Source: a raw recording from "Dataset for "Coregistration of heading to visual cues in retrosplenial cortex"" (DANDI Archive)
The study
The authors use two-photon calcium imaging in awake head-fixed mice, inside a round air-floated chamber with visual cues on its wall, to ask how retrosplenial cortex relates the sense of heading to visual landmarks. The collection includes local excitatory neurons and incoming axons, and chambers turned by a motor or by the mouse, or the mouse itself turned.

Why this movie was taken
It is one of many recordings, not chosen for what it shows. A motor turns the chamber, wall and floor, around female mouse SKKS089, with the first of two wall-cue sets swapped between recordings; first rotation block, lit according to the protocol. Excitatory neurons express GCaMP6s (Slc17a7-Cre transgenic; brighter when calcium rises with firing). One grey fluorescence panel, 1.63 µm per pixel. 150 frames, 0.4 s apart, 0 to 59.6 s (timed at 10 raw frames/s as in the paper; the file states about 20). Heading relative to the chamber starts at 202 degrees; full turns end at 18.2, 36.1 and 54.5 s. Cue positions were not recorded. Each frame averages 4 raw frames, cropped, shrunk and lightly smoothed, with fixed contrast. Sideways motion was corrected by rigid shifts; focus shifts remain and bleaching is uncorrected. Only the first 600 of 7550 raw frames are shown.

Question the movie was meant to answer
Does the activity of individual retrosplenial neurons vary with heading relative to the chamber, and is any such pattern repeated across turns?

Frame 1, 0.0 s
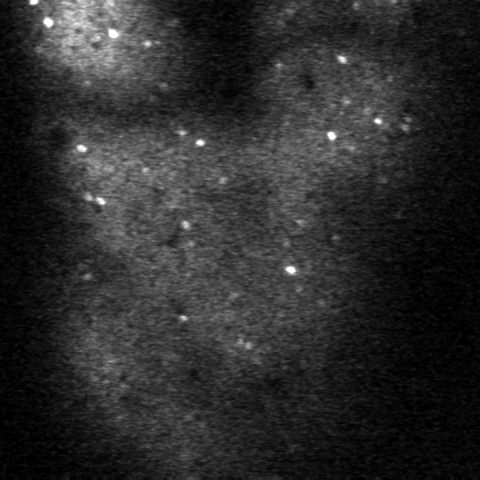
The mouse's retrosplenial cortex is at work here, a region that combines visual landmarks with an internal sense of heading supplied by head-direction circuits, including anterior thalamus. Its excitatory neurons express GCaMP6s. When one fires, calcium enters through voltage-gated channels and the sensor brightens, then fades over a second or more, so the signal is a delayed, smoothed trace of spiking. The head is fixed while a motor turns the wall and floor, so visual cues sweep past without matching vestibular input from head rotation. If a neuron follows heading relative to the chamber, it should brighten at about the same angle on each roughly 18 s turn.

At 202 degrees, activity looks sparse: about a dozen compact, cell-body-sized spots stand out strongly, with dimmer ones among them, while most neurons merge into a diffuse glow from neuropil and out-of-focus cells. Small dark spots are probably quiet cell bodies or vessels in cross-section, and the broad dark bands are probably shadows of large surface vessels, so the patchy background is not a map of activity. One frame cannot separate neurons firing now from cells with permanently high fluorescence, such as overfilled or unhealthy ones; only their changes across turns can.

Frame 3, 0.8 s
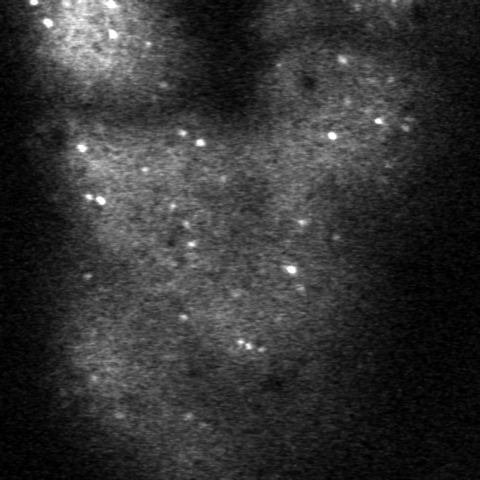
A small set of neurons has probably fired bursts while the chamber turned about 16 degrees. A close group of three cells brightens, slightly by 0.4 s and clearly by 0.8 s. A neuron near the middle of the field and another nearer the large steady cell rise mainly in the second step, as does one within the brightest patch of neuropil. This speed suits GCaMP6s, which takes a few hundred milliseconds to climb as calcium enters.

The diffuse glow rises too, by about 15% across the whole tissue by 0.8 s. Shared arousal, a settling focal plane or the start of recording could cause that, so part of the joint rise need not be cell-specific. Other cells dim, including a close neighbour of the middle riser, probably as calcium is cleared after earlier firing. Such opposite changes side by side cannot come from the shared brightening alone, though a small focus shift could contribute. Several of the brightest cells barely change, but near the display limit they could hide modulation.

Active cells are therefore changing within a second. Whether heading drives this, rather than arousal or spontaneous firing, needs the same angle to return near 18 s.

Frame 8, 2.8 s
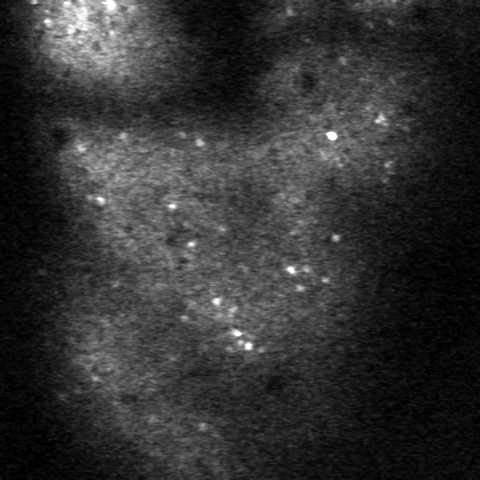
The active set of retrosplenial neurons is turning over as the chamber rotates about 40 degrees. Just above the group of three cells, one neuron starts to brighten by 1.2 s and another by 1.6 s, and both are strong by 2.4 s. A cell to their other side climbs to about 2.0 s and holds. Within the trio, one member stays bright while its two partners weaken.

Meanwhile several of the brightest cells fade over one to two seconds, including those along the field's edge and in the brightest neuropil. That gradual decline suits calcium clearance and GCaMP6s decay after firing stops, so these cells were not permanently bright, as the display limit had left possible. One strong cell still barely changes.

Neurons preferring different headings would probably hand over this way, but so would shifting arousal or spontaneous activity. A slight focus shift may add to the fading, though it explains staggered rises less well. The same angles return at about 19 to 21 s.

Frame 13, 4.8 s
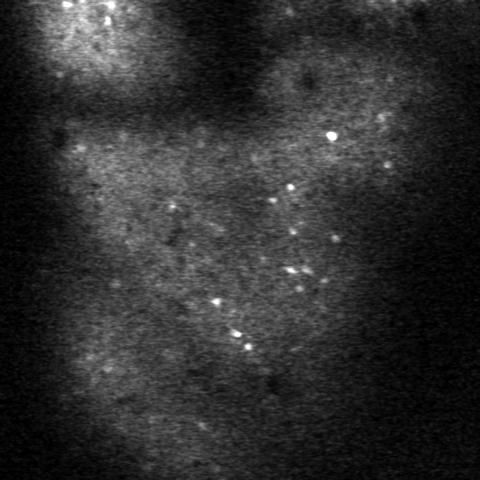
Another small group of neurons joins the active set as the chamber turns roughly 40 degrees further. They lie between the large steady cell and the bright cluster below it. One appears by 3.2 s, is strongest around 4.0 s and then eases. A second emerges at 4.0 s and keeps climbing to 4.8 s, when a third, beside it, rises within one step. Staggered onsets suggest separate bursts of firing rather than one shared pulse.

The cells that were fading on the opposite side of the field mostly sink toward background, as calcium clears. Several neurons in and near the cluster stay bright for more than two seconds, probably because they keep firing, as broad heading tuning would allow, though slow sensor decay contributes.

Some dark spots blur, so a small focus shift may add to the dimming. If heading drives the newcomers, they should return in order near 21 to 23 s.

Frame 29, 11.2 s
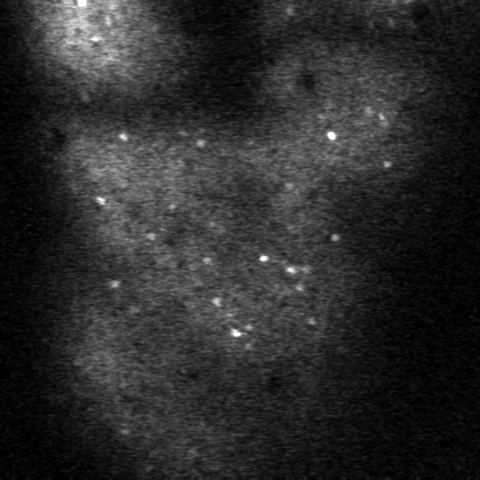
Retrosplenial activity has largely changed hands over another 125 degrees or so of chamber rotation. Two neurons on the side of the field away from the large steady cell switch on by 6.0 s, and a third joins by 6.8 s. A neuron beside the lower bright cluster appears weakly at 6.0 s, dips, then climbs from 8.0 s and stays strong. Two dimmer cells come up around 9.2 s. The first two remain bright for about five seconds, too long for sensor decay after one brief burst, so they probably keep firing across roughly 100 degrees.

Most of the previous group near the large steady cell fades, but one dims by 6.8 s, recovers at 8.0 to 9.2 s, then fades. That double peak fits a single preferred heading poorly; two preferred angles or non-heading input could produce it.

The steady cell hardly changes, but it sits at the display limit, so its constancy cannot show that its firing or the focal plane held still. Heading predicts the first newcomers again near 24 s.

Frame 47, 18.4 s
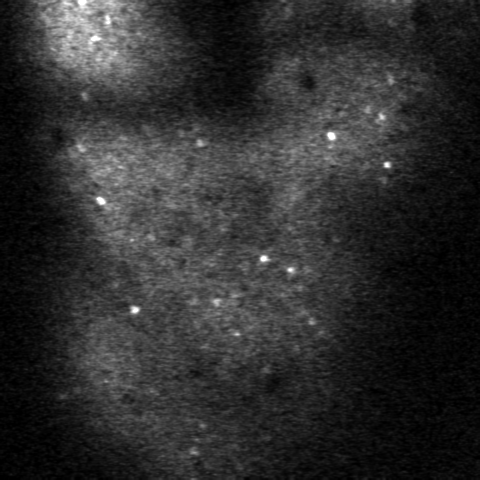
Retrosplenial neurons pass activity on through the last 140 degrees or so of the first turn, then several rise together just before the starting heading returns. The strong cell in the lower cluster stays bright to 14.4 s, then fades over about two seconds. It came up at 1.2 s, so its firing probably spans some 260 degrees. A cell along the upper dark band, also bright in the first two seconds, rises at 11.6 to 12.4 s and eases over three to four seconds, more like one burst followed by calcium clearance.

At 17.6 s, about 12 degrees short of a full turn, the mid-field neuron beside the lower bright cluster, one at the tissue's edge and several others brighten within one step. The mid-field neuron's neighbour dims, which uniform brightening would not produce. This mid-field neuron is not the one that rose near the middle at 0.8 s, which stays dim, so the opposite changes seen then are not repeated.

The edge neuron was bright in the first seconds too, a first hint of heading dependence. However, it and the mid-field neuron were also bright at 12.4 s and dim around 16 to 17 s, so a single preferred heading fits poorly; two preferred angles or shared arousal could explain it. The second turn must decide.

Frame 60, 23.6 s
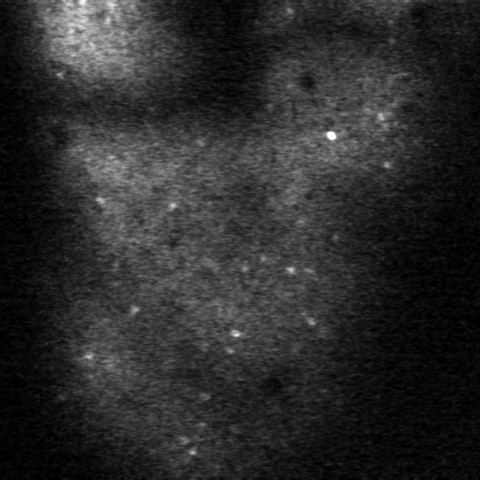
Retrosplenial neurons again hand activity on as the chamber repeats the first 100 degrees or so, but not as a clear copy of the first turn. The mid-field neuron fades from 18.4 s to near background by 23.6 s, while its neighbour strengthens at 19.2 to 20.0 s before easing. The neighbour was also bright, and the mid-field neuron dark, early in turn one.

The cell along the upper dark band brightens at 19.6 to 20.8 s, roughly 30 to 50 degrees into the turn. It was bright over much the same headings at 0 to 2.4 s, a better hint of repetition, although it also rose at 12 s. The strong lower-cluster neuron climbs again from 20.8 s, reaches its peak near 22.0 s and eases, but its first-turn rise came about 40 degrees earlier. The edge cell stays bright to 22.0 s, when a partner joins it, and both have dimmed by 22.8 s.

Between the large steady cell and the mid-field pair, one cell appears by 20.4 s and is strongest near 21.2 s. It lies beside the group that rose in sequence at 3.2 to 4.8 s, and none of those three returns. Tuning may be weak or unreliable, or arousal may be scaling responses; loss of some cells through a change of depth is also possible.

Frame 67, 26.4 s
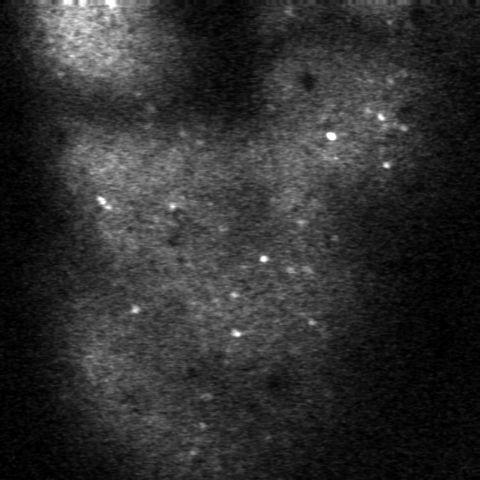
Several retrosplenial neurons come up together as the chamber turns about 56 degrees further. Between 24.0 and 24.4 s the mid-field neuron, the edge cell with its partner, and one cell beyond the large steady cell all brighten, while the mid-field neuron's neighbour dims. The mid-field neuron stays bright for two seconds, so it probably keeps firing. A cell below it appears at 25.6 s, and others beyond the steady cell strengthen by 26.4 s.

The edge pair rises close to the 24 s prediction, but it was also bright at 22.0 s, so this is weak evidence for heading tuning. The strongest newcomer of 6.0 s and the one that joined at 6.8 s both stay dark, so that first-turn set as a whole does not come back.

One cell near the middle loses almost half its brightness between 23.6 and 24.0 s, faster than GCaMP6s normally decays, so tissue movement in depth probably contributes. A focus shift can brighten one cell and dim its neighbour if they lie at different depths. Shared arousal could also explain the joint rise.

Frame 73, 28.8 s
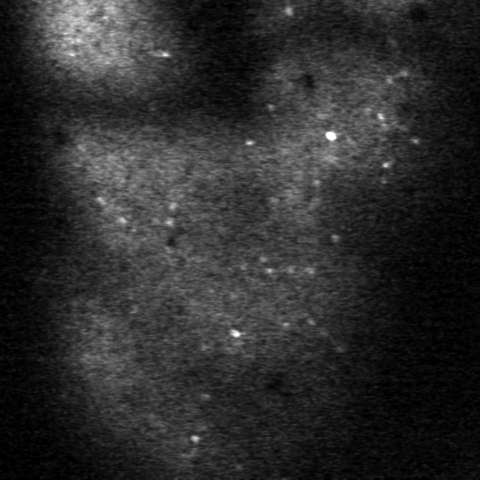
Retrosplenial activity passes to a new set of neurons as the chamber turns about 48 degrees further. The mid-field neuron fades over roughly two seconds, and the edge pair weakens by 27.6 s, at a pace that suits calcium clearance after firing slows.

As they fade, other cells come up at different times. Between the edge pair and the mid-field neuron, one cell already up at 26.4 s is joined by close companions at 27.2 s. A neuron near the lower margin of the tissue rises at 27.6 s, another near the edge pair at 28.0 s, and one beside the mid-field neuron by 28.4 s. The motion-corrected frame is filled along its margin from 26.8 to 27.6 s, so tissue movement may have helped the first of these into view; the later, staggered onsets suggest separate runs of firing better than one shared arousal pulse.

A cell along the upper dark band also brightens from 28.4 s. It lies about 80 µm from the one that rose at 12.4 s and was dark in the first turn, so this is a new participant rather than an early repeat.

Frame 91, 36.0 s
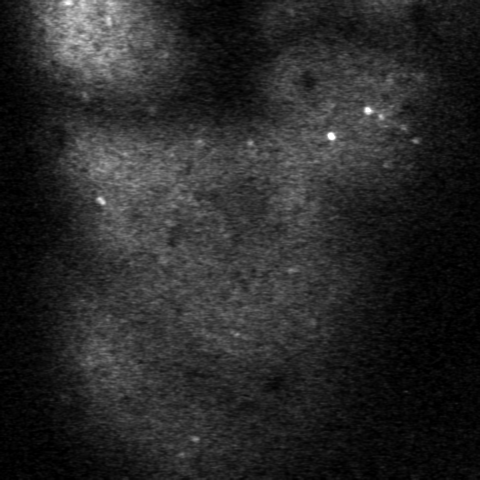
As the second turn ends, retrosplenial activity narrows to a few strong neurons over about 144 degrees. The neuron at the tissue's edge is bright by 29.2 s, stays so to 35.2 s and then dips slightly, so it probably fires for about six seconds. Beyond the large steady cell, a neuron strengthens from 30.0 to 31.6 s and stays bright as its neighbour fades.

The edge cell's brightness near 30 s matches its activity at 12.4 s, but it outlasts the first-turn response and dips near the starting heading, where it previously rose. The strong lower-cluster neuron fades from 32.0 s, within about 10 degrees of where it began to fall at 14.4 s in turn one. That is the closest repeat so far, although its two rises came about 40 degrees apart.

Several cells brighten at 34.0 s as the frame margin fills, so tissue movement probably contributes there. The fine texture of the tissue has also been changing steadily since the first seconds, although large vessels keep their places. A slow drift in depth is therefore likely and could remove cells from view without any change in firing. The joint rise at the end of turn one is not matched by 36.0 s.

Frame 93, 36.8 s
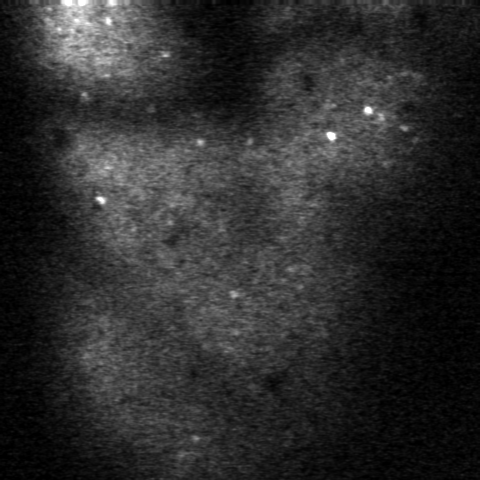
Several retrosplenial neurons brighten together just after the starting heading returns, more than a second later in the turn than the joint rise that ended turn one. By 36.8 s, about 14 degrees into the third turn, the edge cell strengthens and a dim neuron near the lower cluster, last seen at 25.6 s, appears within one step. The mid-field neuron that led the earlier rise stays dark. A neuron along the upper dark band also brightens as its neighbour dims. One cell beside the brightest neuropil had already risen at 36.4 s.

The dark-band neuron is the one that was bright at 0 to 2.4 s and 19.6 to 20.8 s, so it has now come up early in three turns, which favours heading for this cell. But it also rose at 12 s, and similar joint rises came at 12.0 and 24.4 s. The tissue clearly moves here: the motion-corrected frame has a filled strip along its margin, and dark spots sharpen or appear as the cells do. A depth shift therefore probably contributes, perhaps because the mouse moved, which could also bring arousal-linked firing. Cells that stay bright and fade slowly afterwards would support real firing.

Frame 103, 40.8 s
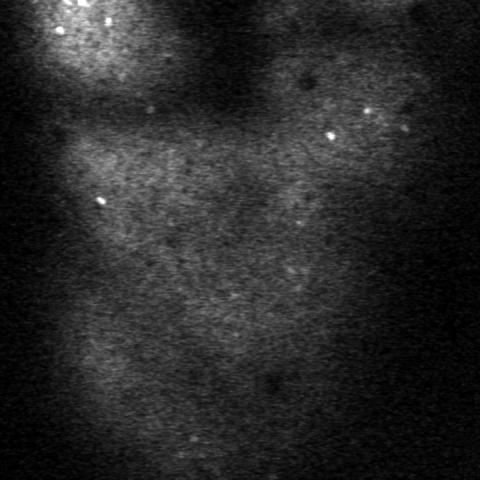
A small repeat at a similar heading may be emerging as the chamber turns about 80 degrees further. A weak neuron between the large steady cell and the lower cluster appears at 39.6 s and is still faintly visible at 40.8 s. It is the cell that rose at 0.8 to 1.6 s and was strongest near 21.2 s, about 16 to 30, 60 and now 70 degrees into a turn. That is a loose hint of heading tuning, although it was also up at 25.6 to 26.4 s and this latest appearance coincides with a filled frame margin, a sign of tissue movement. The group that rose in sequence at 3.2 to 4.8 s does not return.

The dim neuron near the lower cluster fades within about a second of 36.8 s, so depth movement probably contributed to that joint rise. It flickers back near 39.2 to 39.6 s as the edge cell strengthens, suggesting movement or shared arousal again.

Within the brightest neuropil, a neuron switches on by 38.4 s and stays strong for over two seconds, so it probably keeps firing. The strong neighbour of the steady cell dims by 40.8 s.

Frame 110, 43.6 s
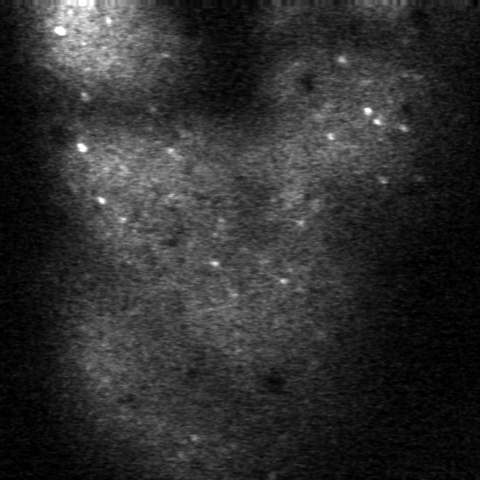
Many retrosplenial neurons come up over about 56 degrees of chamber rotation, and they are largely a different set from the one active at this angle before. One far from the edge cell climbs from about 41.6 s, as does a second edge neuron nearer the dark band, strong by 42.8 s. A central neuron and a cell near the original edge neuron strengthen sharply between 42.4 and 42.8 s and stay bright to 43.6 s, when two close cells beyond the large steady cell also brighten.

That is roughly 130 degrees into the turn, close to the joint rise at 24.4 s and the onsets at 6.0 s. But the cells do not match: the central neuron, some 75 µm from the mid-field one, was dark through the first two turns, and the mid-field neuron stays dark now. Conversely, the second edge neuron, the cell far from it and one of the close pair were last strong together at 0 to 2 s, more than 100 degrees away in heading. Neither comparison supports heading dependence; shared arousal could recruit such a set.

The original edge cell weakens, and the large steady cell dims after 41.2 s, so "steady" no longer holds. Tissue glow rises by over 10% and the margin fills, so a depth shift probably contributes too.

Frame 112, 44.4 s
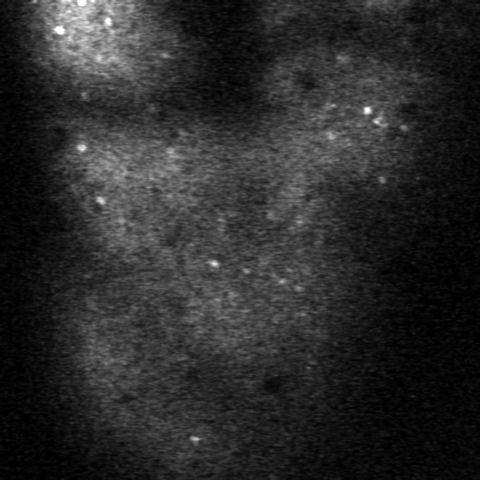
Many of the retrosplenial neurons that came up together now dim together, over only about 16 degrees of rotation. The two edge neurons are dimmer by 44.4 s, while a fainter neighbour and several cells on the opposite side also sink. This is fast for GCaMP6s, and it coincides with some dark spots blurring and the filled margin shrinking, so the tissue probably shifted back in depth while calcium was also being cleared. Part of the rise at 43.6 s was therefore probably movement.

Two behaviours do not follow the common fall. The central neuron stays bright, as does one of the two close cells opposite, so they may still be firing. A neuron near the lower margin brightens at 44.0 s and is still up one step later. It is the one that rose at 27.6 s, so it returns about 30 degrees early, a loose repeat at best, and it also strengthened at 34.0 to 34.4 s, at a different heading.

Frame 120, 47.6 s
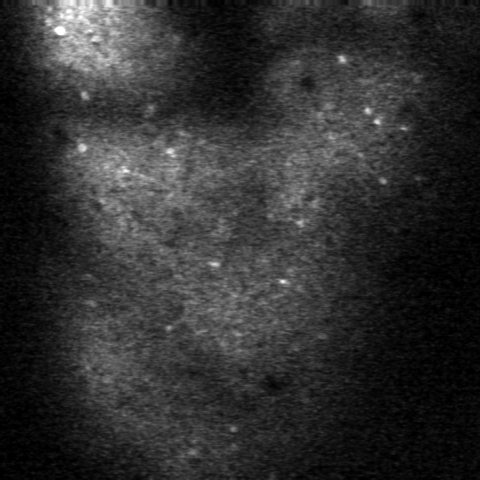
The central neuron keeps firing, probably, while retrosplenial activity passes to other cells over about 64 degrees. It stays bright through 47.6 s, some five seconds and 100 degrees since 42.4 s, too long for one decaying burst. It was dark at these headings in turns one and two, so if it is tuned, the tuning was hidden then or has only now appeared; slow depth drift could also have brought the cell into view.

Around it, the lower-margin neuron fades over about two seconds, as calcium clearance would allow, while a cell beside it appears weakly by 47.2 s. Another below the central neuron rises from 46.4 s, peaks near 47.2 s and eases. Opposite, a neuron near the dark band climbs gradually from 46.0 s. These staggered courses look like separate firing. The original edge neuron, bright for much of the first 45 s, has sunk to background.

At 47.6 s several cells brighten within one step, including one beyond the central neuron and the second edge neuron. That second edge cell was dim at matching headings in earlier turns, when the original one was bright. The filled margin widens and a thin process, probably a neurite, comes into view, so depth movement may contribute.

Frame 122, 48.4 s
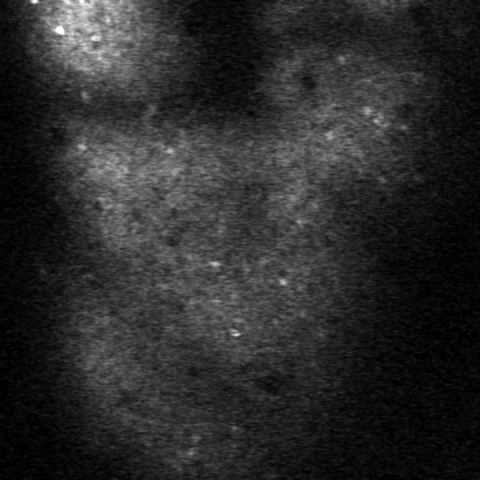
The joint rise at 47.6 s falls apart over about 16 degrees of rotation, so tissue movement probably produced much of it. The weak cell below the central neuron and a spot in the neuropil opposite the edge neurons drop sharply by 48.0 s, faster than GCaMP6s normally decays, as the filled margin also disappears. By 48.4 s the second edge neuron and several other cells have weakened, and new dark spots have sharpened, suggesting that the focal plane moved rather than simply blurred.

Two neurons go the other way. The strong lower-cluster neuron of turns one and two reappears at 48.0 s and holds at 48.4 s, and another near the edge rises at 48.0 s before easing. They may be starting to fire or coming into focus; a slow fade would favour firing. The lower-cluster neuron was also bright at this heading in both earlier turns, so its return fits a broad preference, but its onset is some 200 degrees later than theirs. The central neuron dims but persists.

This heading matches 12.4 and about 30 s, when the original edge neuron was strong. It is now near background, which gives its heading tuning little support.

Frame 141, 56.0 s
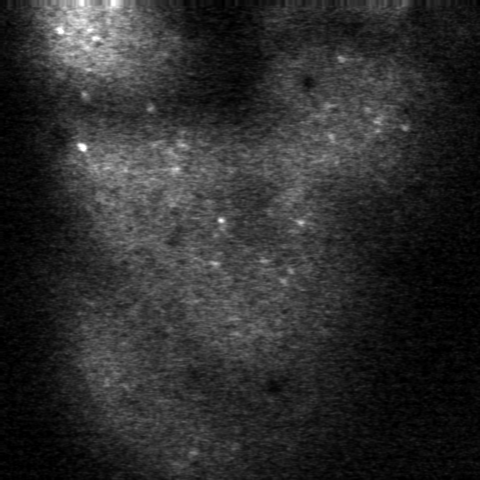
The second edge neuron is probably firing again as the third turn ends and the fourth begins, about 150 degrees of rotation in all. It brightens at 50.8 s, dips at 52.0 to 52.4 s, is bright again by 53.2 s and is as strong at 56.0 s. It was also bright in the first three seconds and faintly near 18 s, but not at 36.8 s, and it was strong at 44.0 s at another heading, so the repeat is loose.

The lower-cluster neuron fades over two to three seconds from 48.4 s, so its rise was probably real firing. Its fall ends at close to the heading where it fell in turns one and two.

Above the central neuron, two cells only about 13 µm apart alternate: one is bright at 50.8 and 56.0 s, the other at 53.6 to 54.0 s. The same small companions appear with the first, as a nearby dark spot softens. The large steady cell also returns, weaker, at 53.2 to 54.4 s before fading. The margin fills and the tissue glow rises by about 10% at 50.8, 53.2 and 56.0 s, so the tissue probably moves between depths, and opposite changes in close neighbours are weak evidence for heading. The second edge cell stays above background across these states, so movement explains it less well.

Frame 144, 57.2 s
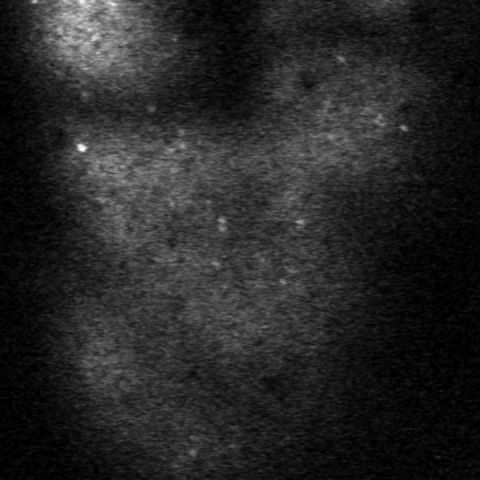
The brighter of the two close neurons above the central one dims as the chamber turns about 24 degrees, probably without any handover to its partner. It falls by about half from 56.0 to 57.2 s, while its partner stays weak and roughly constant, so the two end up looking alike and are clearly two cells rather than one shifting sideways. The fade is slow enough for calcium clearance. However, the small companions below fade too, tissue glow falls by more than 10%, one dark spot near the pair sharpens and the filled margin disappears, so depth movement probably contributes. The handover at 18.4 to 20.0 s involved a different pair, so this is not a repeat of it.

The second edge neuron stays strong while most cells near the pair dim, making continued firing more likely. It has now been bright since 53.2 s, roughly 80 degrees. The edge activity at 18.4 to 22.0 s came from the original edge neuron, which is dark now, so the overlap in heading is no evidence of tuning in either cell.

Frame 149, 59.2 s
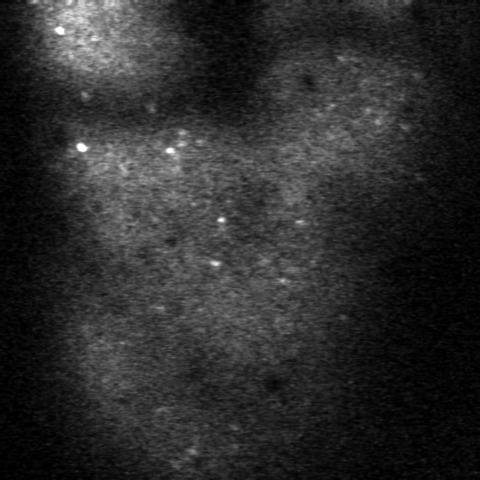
Several retrosplenial neurons are probably starting or renewing runs of firing as the chamber turns about 40 degrees further. The close neuron that dimmed by 57.2 s recovers, strengthening to 58.0 s and holding, while its partner stays weak. The central neuron below them climbs from 57.6 to 58.8 s. The cell in the brightest neuropil recovers from a brief dip and is strong again by 58.4 s, and one near the upper dark band switches on within one step at 58.8 s. These staggered, sustained rises suit calcium entry better than one depth shift, although the lower dark spot sharpens, so movement may contribute.

These rises give little support to heading. The central neuron was dark at this angle in all three earlier turns, and the neuropil cell has been bright almost continuously since 38.4 s, through more than a full turn. The second edge neuron stays strong, but it was not active at this heading in turns two or three.

The weak neuron between the large steady cell and the lower cluster is up from 55.6 to 58.4 s. It has now risen within the first 90 degrees of all four turns, though not at one fixed angle and also at other headings. Reliable tuning remains unproven.

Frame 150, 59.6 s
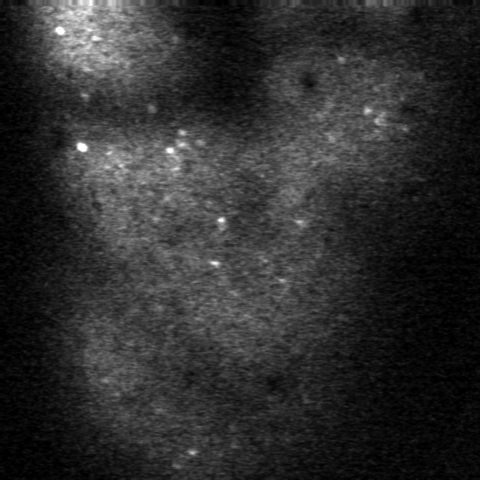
The strongest retrosplenial neurons probably keep firing as the chamber turns about 8 degrees further, to roughly 100 degrees into the fourth turn. The brighter of the close pair, the central neuron below it, the second edge neuron and the neuropil cell stay bright although the tissue appears to shift in depth: one dark spot disappears while another sharpens, and the filled margin returns. Their persistence supports the reading at 59.2 s that their rises reflect calcium entry, though slow sensor decay could also carry them across one step.

Smaller spots appearing together in the neuropil and near the upper dark band, while a faint lower cell fades, are more likely moving into or out of focus than responding to a heading.

Over just over three turns, individual neurons clearly vary and a few rises or falls recur at similar angles, but none repeats reliably. The tissue seen now differs in fine texture from that of the first turn, so slow depth drift, with brief movement and arousal, remains a plausible cause of much of the turnover. Heading tuning is neither shown nor excluded here; more turns at a stable depth would help separate them.

